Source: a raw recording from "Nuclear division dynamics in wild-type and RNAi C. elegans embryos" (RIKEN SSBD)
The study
A collection of 3D time-lapse DIC recordings of early C. elegans embryos, either wild type or with one gene silenced by RNAi, made to measure nuclear division dynamics.

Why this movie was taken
It is one recording of many, not chosen for what it shows, so it may be uneventful. It films one embryo after RNAi of rpl-23 (B0336.10); another recording of the same RNAi and several wild-type (N2) recordings are in the same set. Imaging is label-free DIC, so there is no fluorescent marker and grey levels do not report any molecule. The six panels are six focal planes of the same embryo, 3.5 µm apart, in reading order; a nucleus can pass from one panel to the next. The stated scale is 0.158 µm per pixel; frames were shrunk, and the record does not say whether the scale refers to the shrunk size. There are 177 frames, 40 s apart, 0 to 117.3 min. Time since fertilisation is not recorded, and anterior is not marked. Each frame was divided by its median brightness, so overall brightness changes between frames cannot be interpreted. 145 frames are missing and black, leaving about 32 usable, so events may fall in gaps.

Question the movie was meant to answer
When and where do nuclei divide in this rpl-23 RNAi embryo, and does this differ from wild type?

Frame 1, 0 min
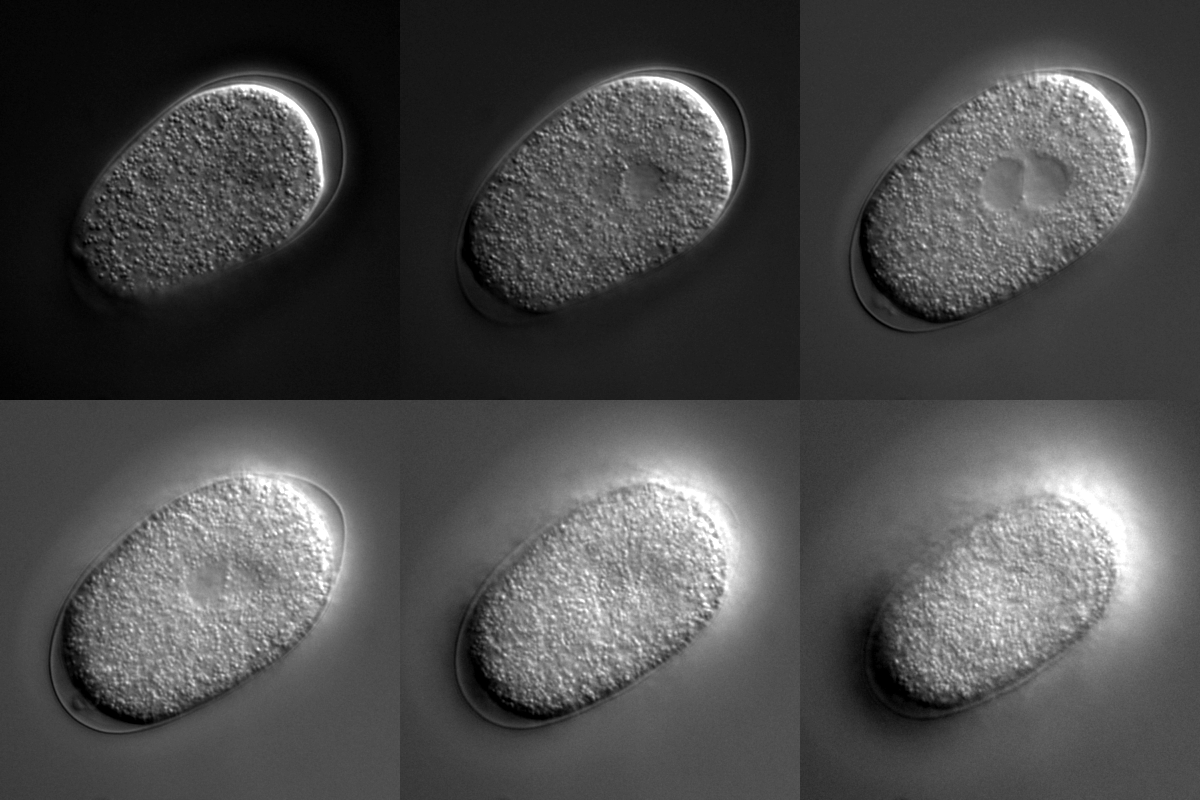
This is a one-cell *C. elegans* embryo shortly before its first mitosis: the egg and sperm pronuclei have met but are still separate. They appear as two smooth, round areas pressed together with a boundary between them, clearest in the third plane. DIC shows them because they exclude the yolk granules and lipid droplets that roughen the cytoplasm. No furrow or spindle is visible.

In wild type, the maternal pronucleus migrates to meet the sperm pronucleus and its centrosomes in the posterior half. Microtubules and dynein then centre and rotate the complex, the envelopes break down, and cortical pulling shifts the spindle posteriorly, giving a larger AB and a smaller P1. AB later divides before P1.

The pair here lies off-centre, so the nearer end is probably posterior. A small body in the gap under the eggshell at the opposite end may be a polar body, which would fit.

*rpl-23* encodes a large-subunit ribosomal protein. Early divisions run largely on maternal products, so RNAi may act mainly by limiting what the mother's germline loaded into the egg, and perhaps new cyclin synthesis. The test is whether division timing, position or asymmetry changes; reaching pronuclear meeting shows that fertilisation and early migration succeeded.

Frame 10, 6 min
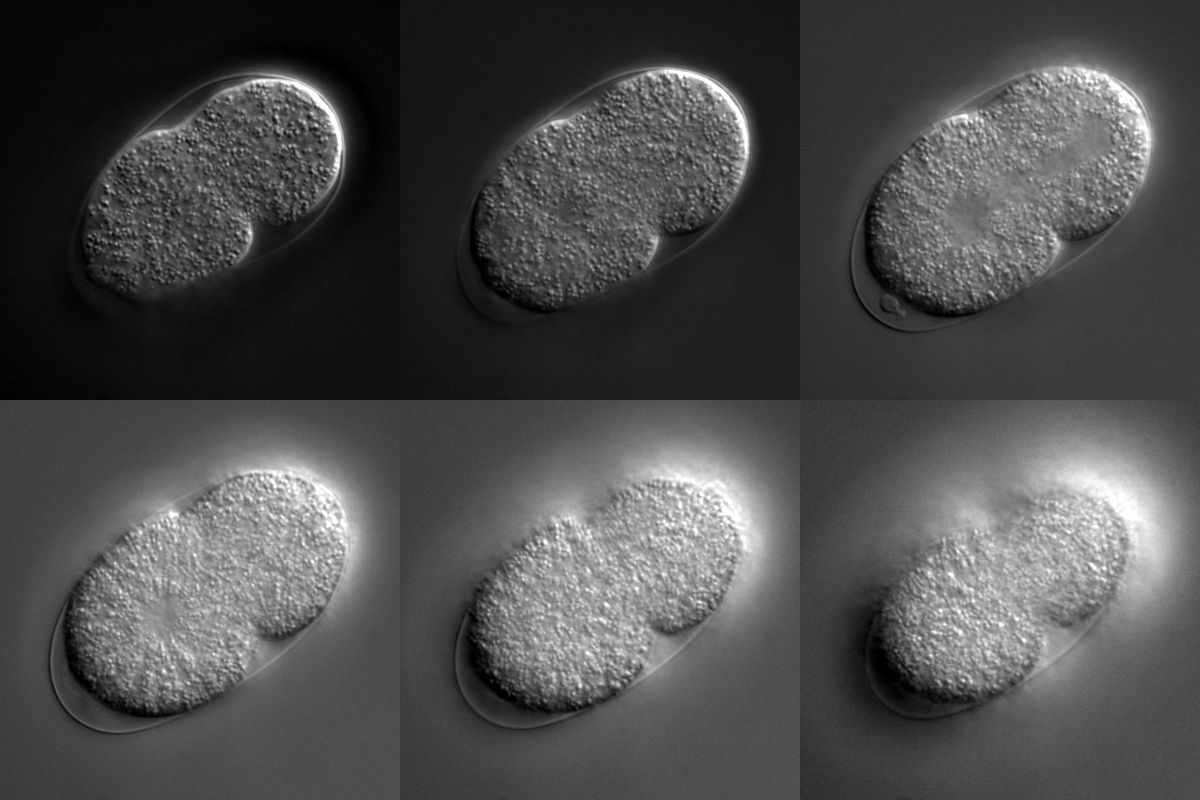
The zygote has gone through its first mitosis and is now in cytokinesis. By 2 min the pronuclear complex had moved to the cell centre, as expected for dynein-driven centration; the pair is still faintly bilobed there, so the pronuclei were closely pressed and probably near envelope breakdown. Breakdown and chromosome separation must fall between 2 and 6 min, unseen.

At 6 min two granule-poor centres mark the separated spindle poles. The anterior one has granules aligned in rays, the trace of astral microtubules; the posterior one is drawn out and lies near its pole. The furrow cuts nearer that end, making a larger presumptive AB and smaller P1, and a body like a polar body at the opposite end supports this orientation. PAR-dependent cortical pulling is the usual cause.

The actomyosin furrow is much deeper on one side, as often happens in wild type, and the daughters are still joined. Nothing here suggests that *rpl-23* RNAi blocks or grossly delays this division.

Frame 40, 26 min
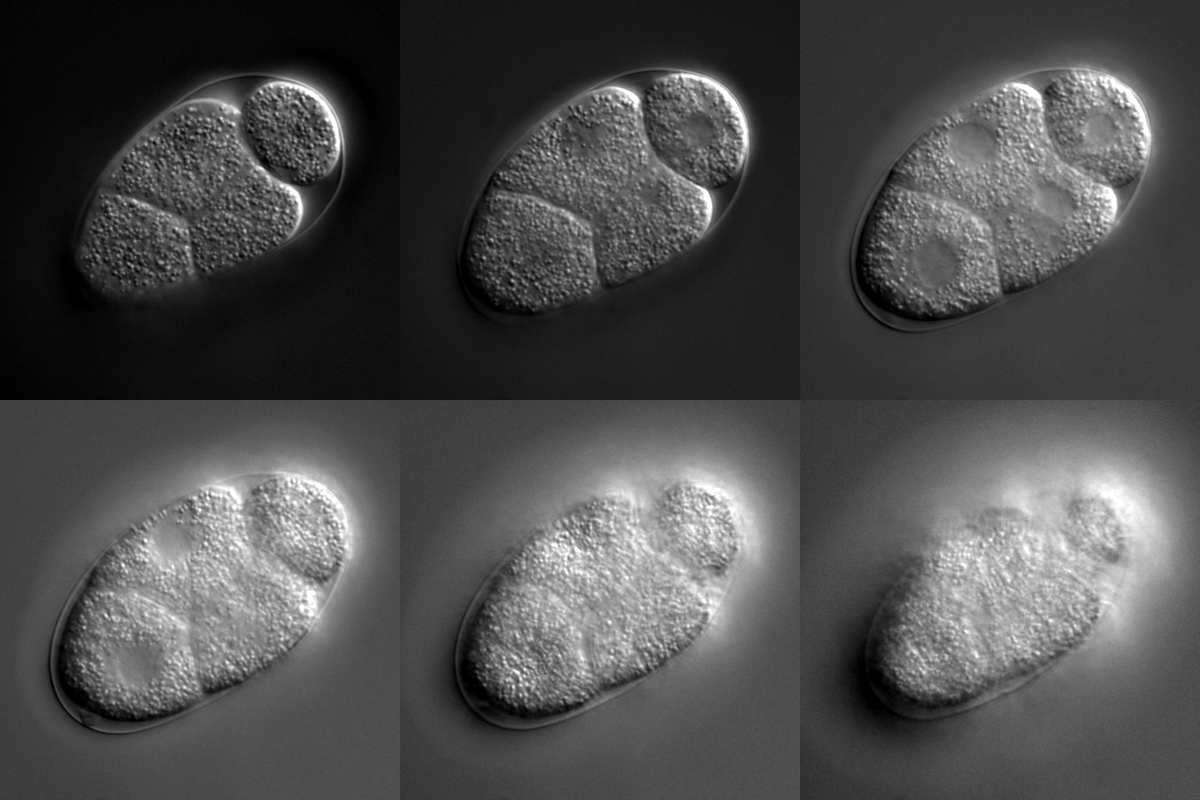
Both daughters of the first division have now divided, giving a four-cell embryo in interphase. The first furrow had closed by 7–9 min, leaving AB clearly larger than P1. At 14 min each still held one large, round nucleus, and AB's had moved from the new cell boundary to the middle of its cell. Both mitoses therefore fell unseen between 14 and 26 min.

At 26 min the cells form the wild-type diamond: ABa anterior, small P2 posterior, and two middle cells in contact. The dorsal one, with a large round nucleus like ABa's, is probably ABp; the ventral one, with a smaller nucleus near P2, is probably EMS. The small nuclei of EMS and P2 suggest that P1 divided after AB, as in wild type, though neither mitosis was seen. In wild type a transverse AB spindle, a rotated P1 spindle and eggshell confinement produce this layout. P2's small size suggests P1 again divided unequally, so cortical polarity was probably passed on.

Four nuclei are visible, one per cell, arguing against failed cytokinesis. Wild-type recordings of the same set reach this stage about as long after their first furrow, some 20 min, so any *rpl-23* delay so far is small.

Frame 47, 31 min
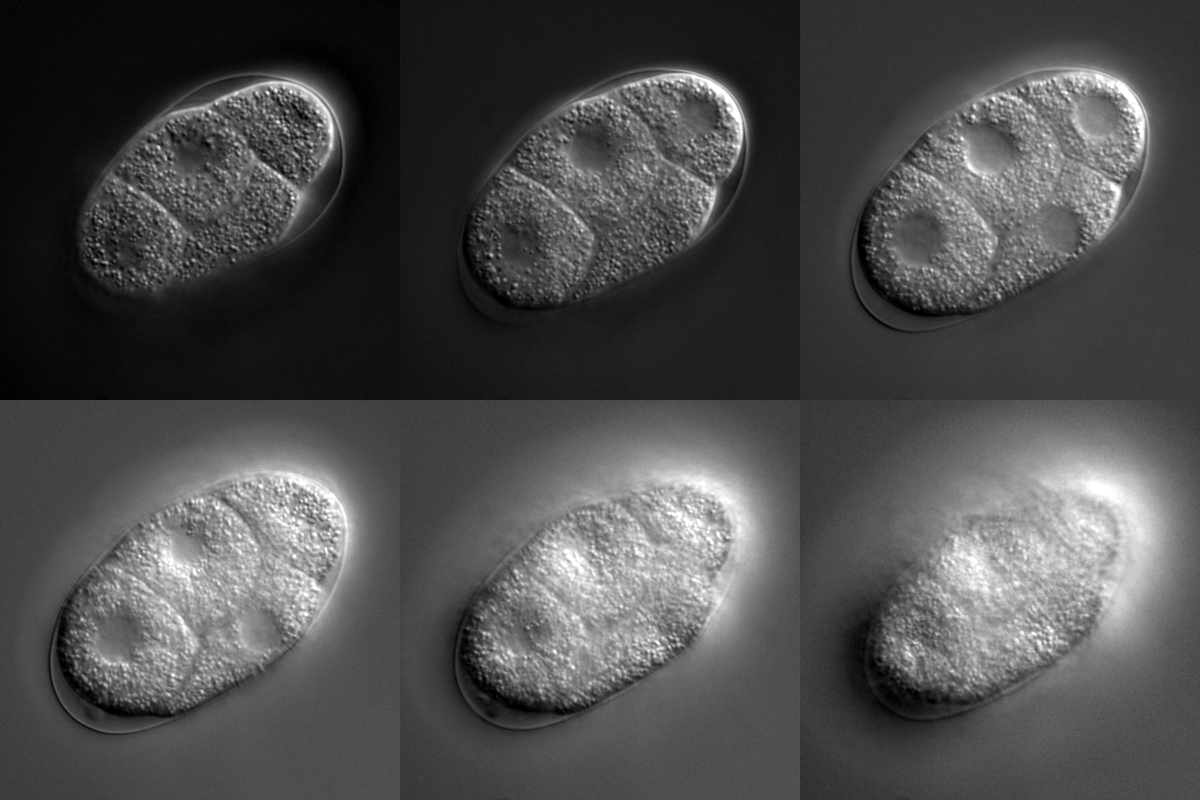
The four-cell embryo has stayed in interphase, and its cells have settled from division into close packing. The P2 and EMS nuclei have grown most, becoming rounder and clearer, probably by importing nuclear proteins and expanding their envelopes as they pass through S phase. The EMS nucleus has also moved away from the P2 border toward its cell's middle, probably carried by centrosomes and microtubules.

Their smaller, border-hugging state at 26 min fits P1 having divided more recently than AB, indirect support for the wild-type order.

P2, rounded earlier, now lies flat against ABp and EMS, as expected when cortical tension relaxes after cytokinesis and adhesion spreads the contacts. In wild type these contacts carry Notch signalling to ABp and Wnt signalling to EMS, which this movie cannot report. A wider gap at the anterior end shows that ABa has drawn back from the eggshell.

No nucleus has broken down, and *rpl-23* RNAi has not prevented nuclear growth.

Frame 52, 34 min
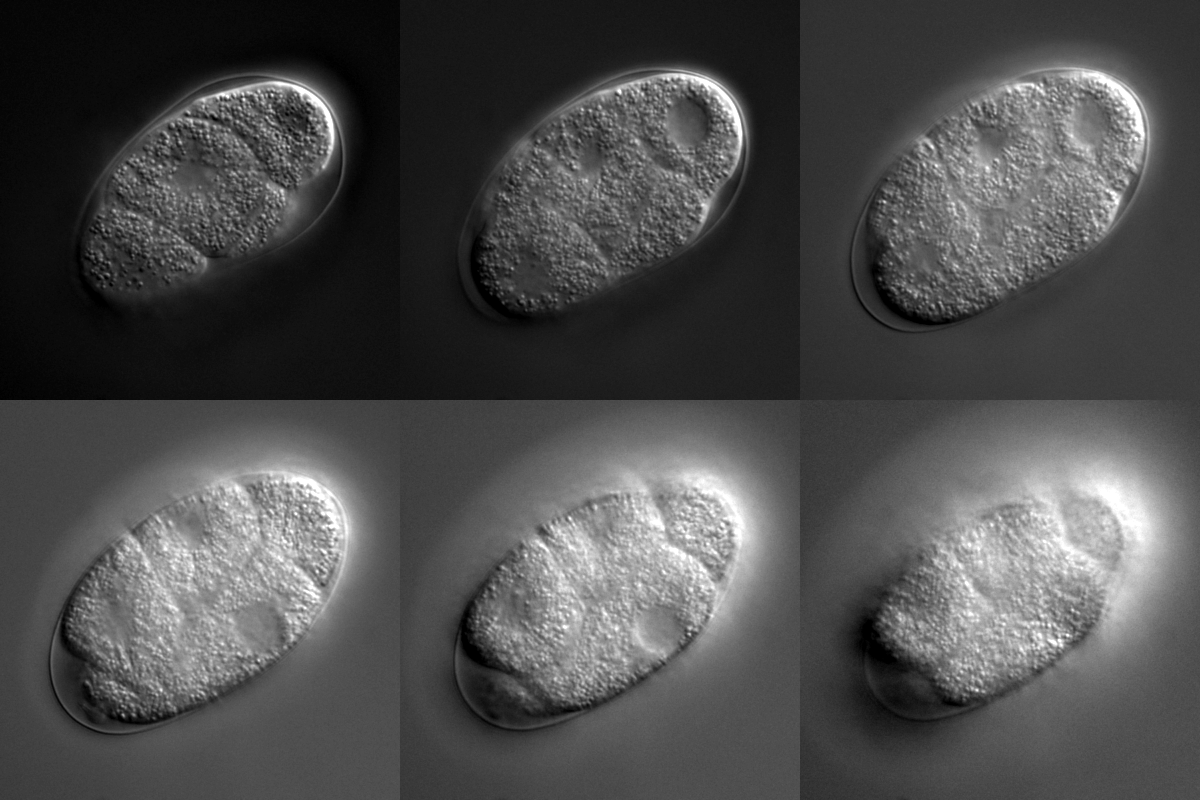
ABa and ABp have entered mitosis together while EMS and P2 remain in interphase, the first direct sign here that the AB lineage cycles faster. By 33 min both AB-daughter nuclei had lost their smooth outlines, consistent with envelope breakdown letting cytoplasm mix with the nuclear contents. By 34 min each cell has granule-poor areas at different places in different depths, probably separated poles of spindles tilted through the focal planes. That suggests anaphase, but no completed furrow is clear. EMS and P2 nuclei stay round and sharply bounded.

The dividing cells have also pushed the embryo out of its flat diamond: the EMS nucleus now lies deeper and P2's shallower, while ABa has pulled further from the anterior eggshell. In wild type, AB daughters divide left–right with a skew, and eggshell confinement makes cells shift or roll; that probably explains this.

So *rpl-23* RNAi preserves AB synchrony and its lead over EMS and P2. This anaphase comes about 28 min after the first furrow, against roughly 25–27 min in four wild-type recordings of the same set, at most a small lag.

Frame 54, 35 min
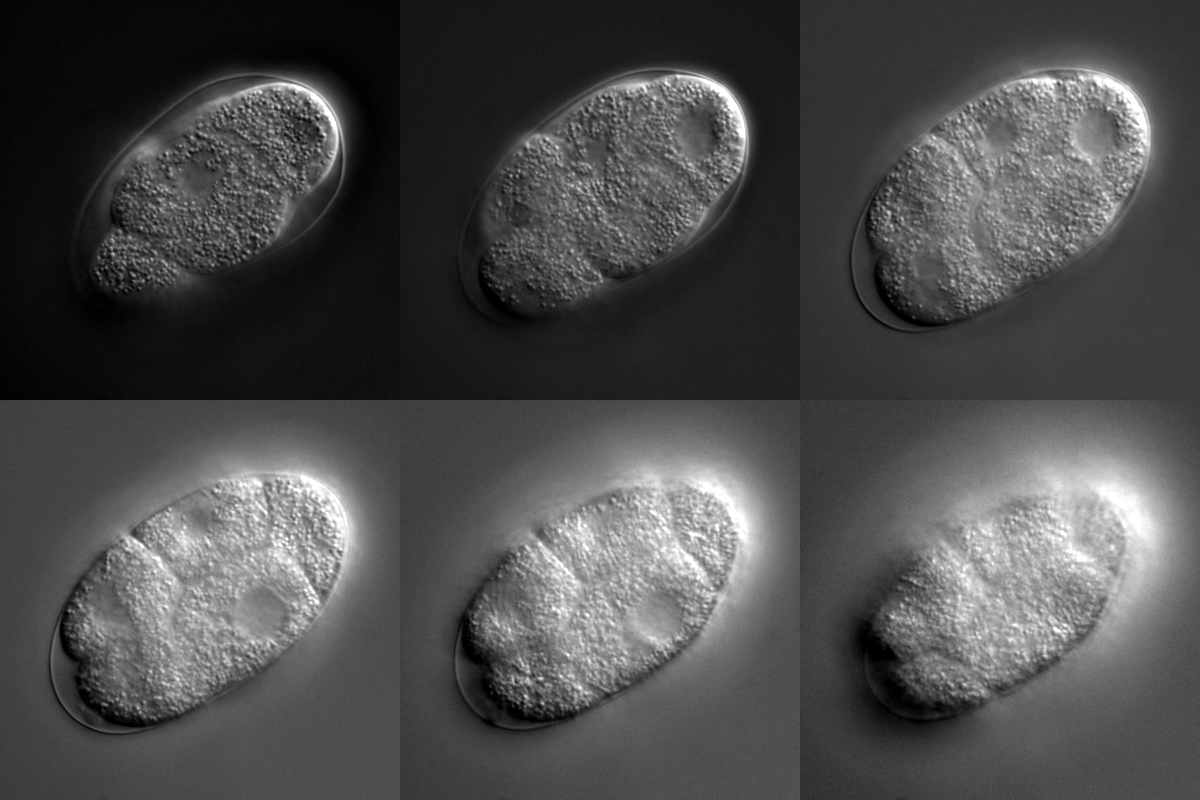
ABa and ABp are moving from anaphase into cytokinesis, turning the four-cell embryo into six cells. This strengthens the earlier reading of separated spindle poles. ABa shows it best: a cleft now indents its anterior surface between two granule-poor centres, one shallower and one deeper, probably where daughter nuclei are re-forming. An actomyosin ring positioned by the spindle would cut here, but abscission cannot be judged. ABp also has one clear area near the top of the embryo and another in deeper planes, as expected for a roughly left–right division, although its furrow is harder to follow.

ABa's daughters are shifting as they separate. The cell mass pulls away from the eggshell in the shallowest plane and fills more of the deep anterior gap, probably from furrowing under confinement.

EMS and P2 keep round, sharply bounded nuclei, so the AB lead holds. EMS's nucleus has come slightly shallower, probably displaced by its dividing neighbours. *rpl-23* RNAi has therefore not blocked anaphase or furrowing in this third round.

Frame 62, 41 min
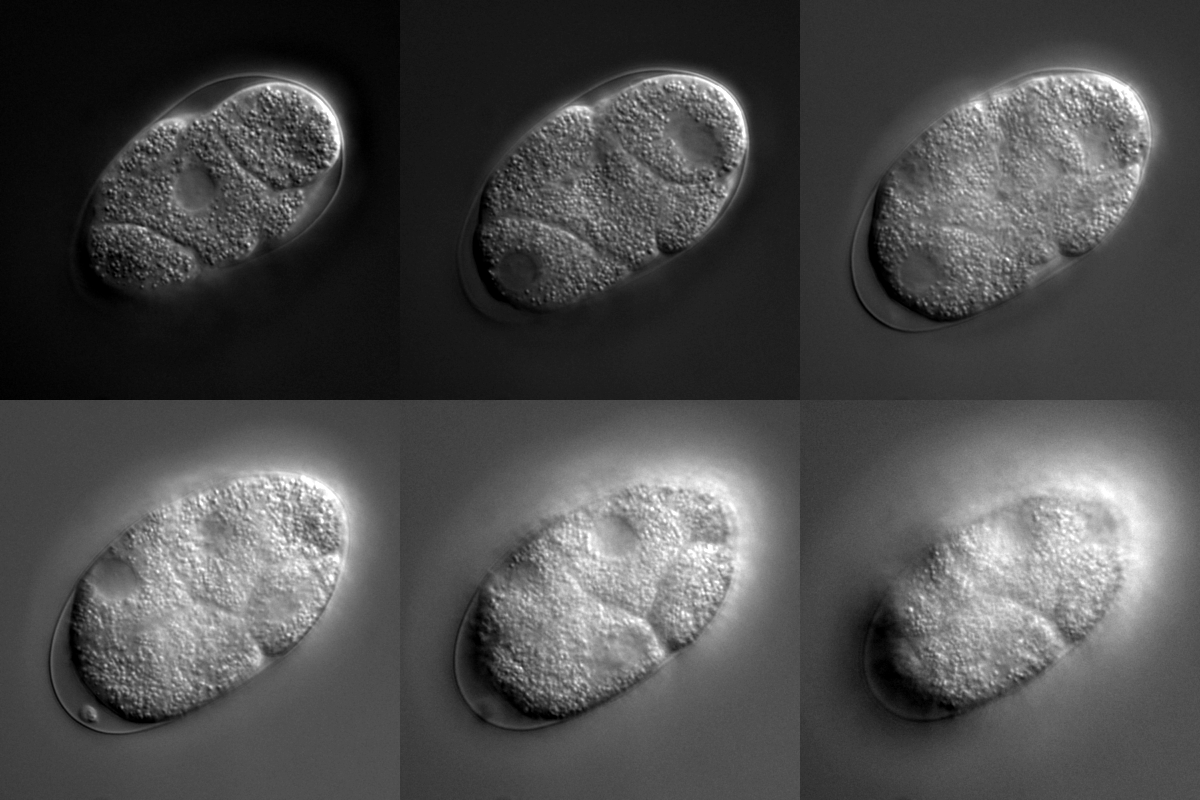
EMS has divided between 35 and 41 min, giving an embryo of probably seven cells. Its single large nucleus is gone. New boundaries on the ventral side enclose two cells with vague, granule-poor areas, probably re-forming nuclei: MS toward the middle and E beside P2. E and MS lie along the long axis; in wild type, P2's Wnt and Src signals orient this spindle and specify E as endoderm, but DIC cannot show whether that happened here.

The four AB granddaughters have returned to interphase, with round nuclei at four sites across shallow and deep planes, confirming the earlier cytokinesis reading. In each pair the shallower nucleus lies further anterior, matching the wild-type left–right skew if the shallow side is left.

P2 remains whole, though its nucleus has lost its crisp edge, possibly as mitosis begins. The order AB daughters, EMS, then P2 therefore survives *rpl-23* RNAi; the gap hides EMS's exact timing.

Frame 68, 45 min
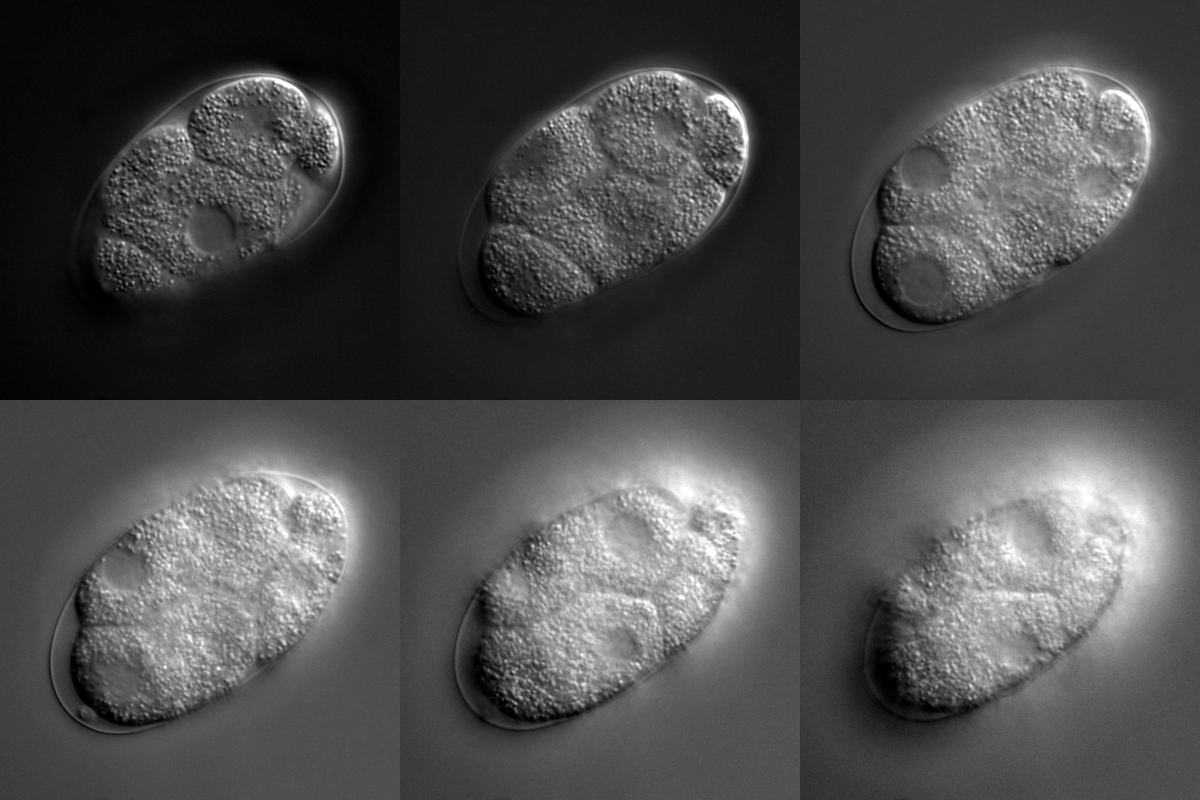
P2 has divided between 41 and 45 min, bringing the embryo to probably eight cells and supporting the earlier suspicion that it was entering mitosis. In its place lie a broad dorsal cell with a granule-poor centre, presumably C, and a much smaller cell with its own nucleus at the posterior tip, presumably P3, beside E. The germline lineage can therefore still divide unequally, probably through PAR polarity and an off-centre spindle. The gap hides the spindle and furrow.

The MS and probable E nuclei are now clearer, consistent with re-formation after EMS division. The AB granddaughters remain in interphase; the probable ABpl nucleus is larger and has moved ventrally, ABal's lies deeper and ABar's shallower. This looks like cells repacking and perhaps turning within the eggshell as C and P3 form. ABar now seems to adjoin C, a contact that in wild type helps orient ABar's next spindle by Wnt signalling.

*rpl-23* RNAi has spared division order and P2 asymmetry.

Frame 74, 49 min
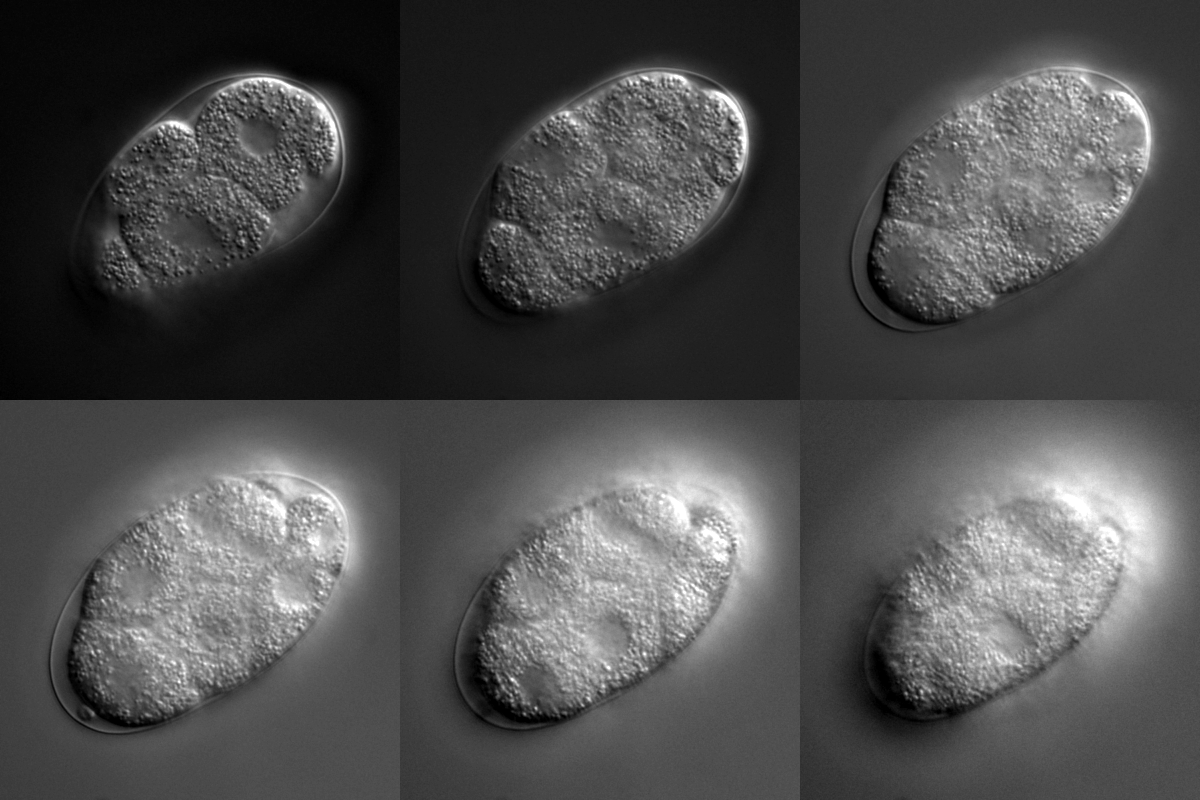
All four AB granddaughters have entered their next mitosis, while MS, E, C and P3 remain in interphase. The round, sharply bounded nuclei of ABal, ABar, ABpl and ABpr have all given way to broad, irregular granule-poor regions, as expected when envelopes break down and spindles exclude yolk granules. ABpr's clear zone is now stretched obliquely beside a bulging surface near P3, possibly an elongating spindle, but no completed furrow is clear and the cell count probably remains eight.

C's nucleus has become round and distinct, consistent with growth after P2 division. C also spreads farther over the posterior end in the shallow planes, while P3 lies deeper, probably displaced as its neighbours round up and repack.

AB synchrony and the AB lead thus survive another round under *rpl-23* RNAi. The AB cells' last envelope breakdown was at about 33 min, so this cycle took roughly 12–16 min, in line with the 14–15 min of wild-type recordings from the same set.

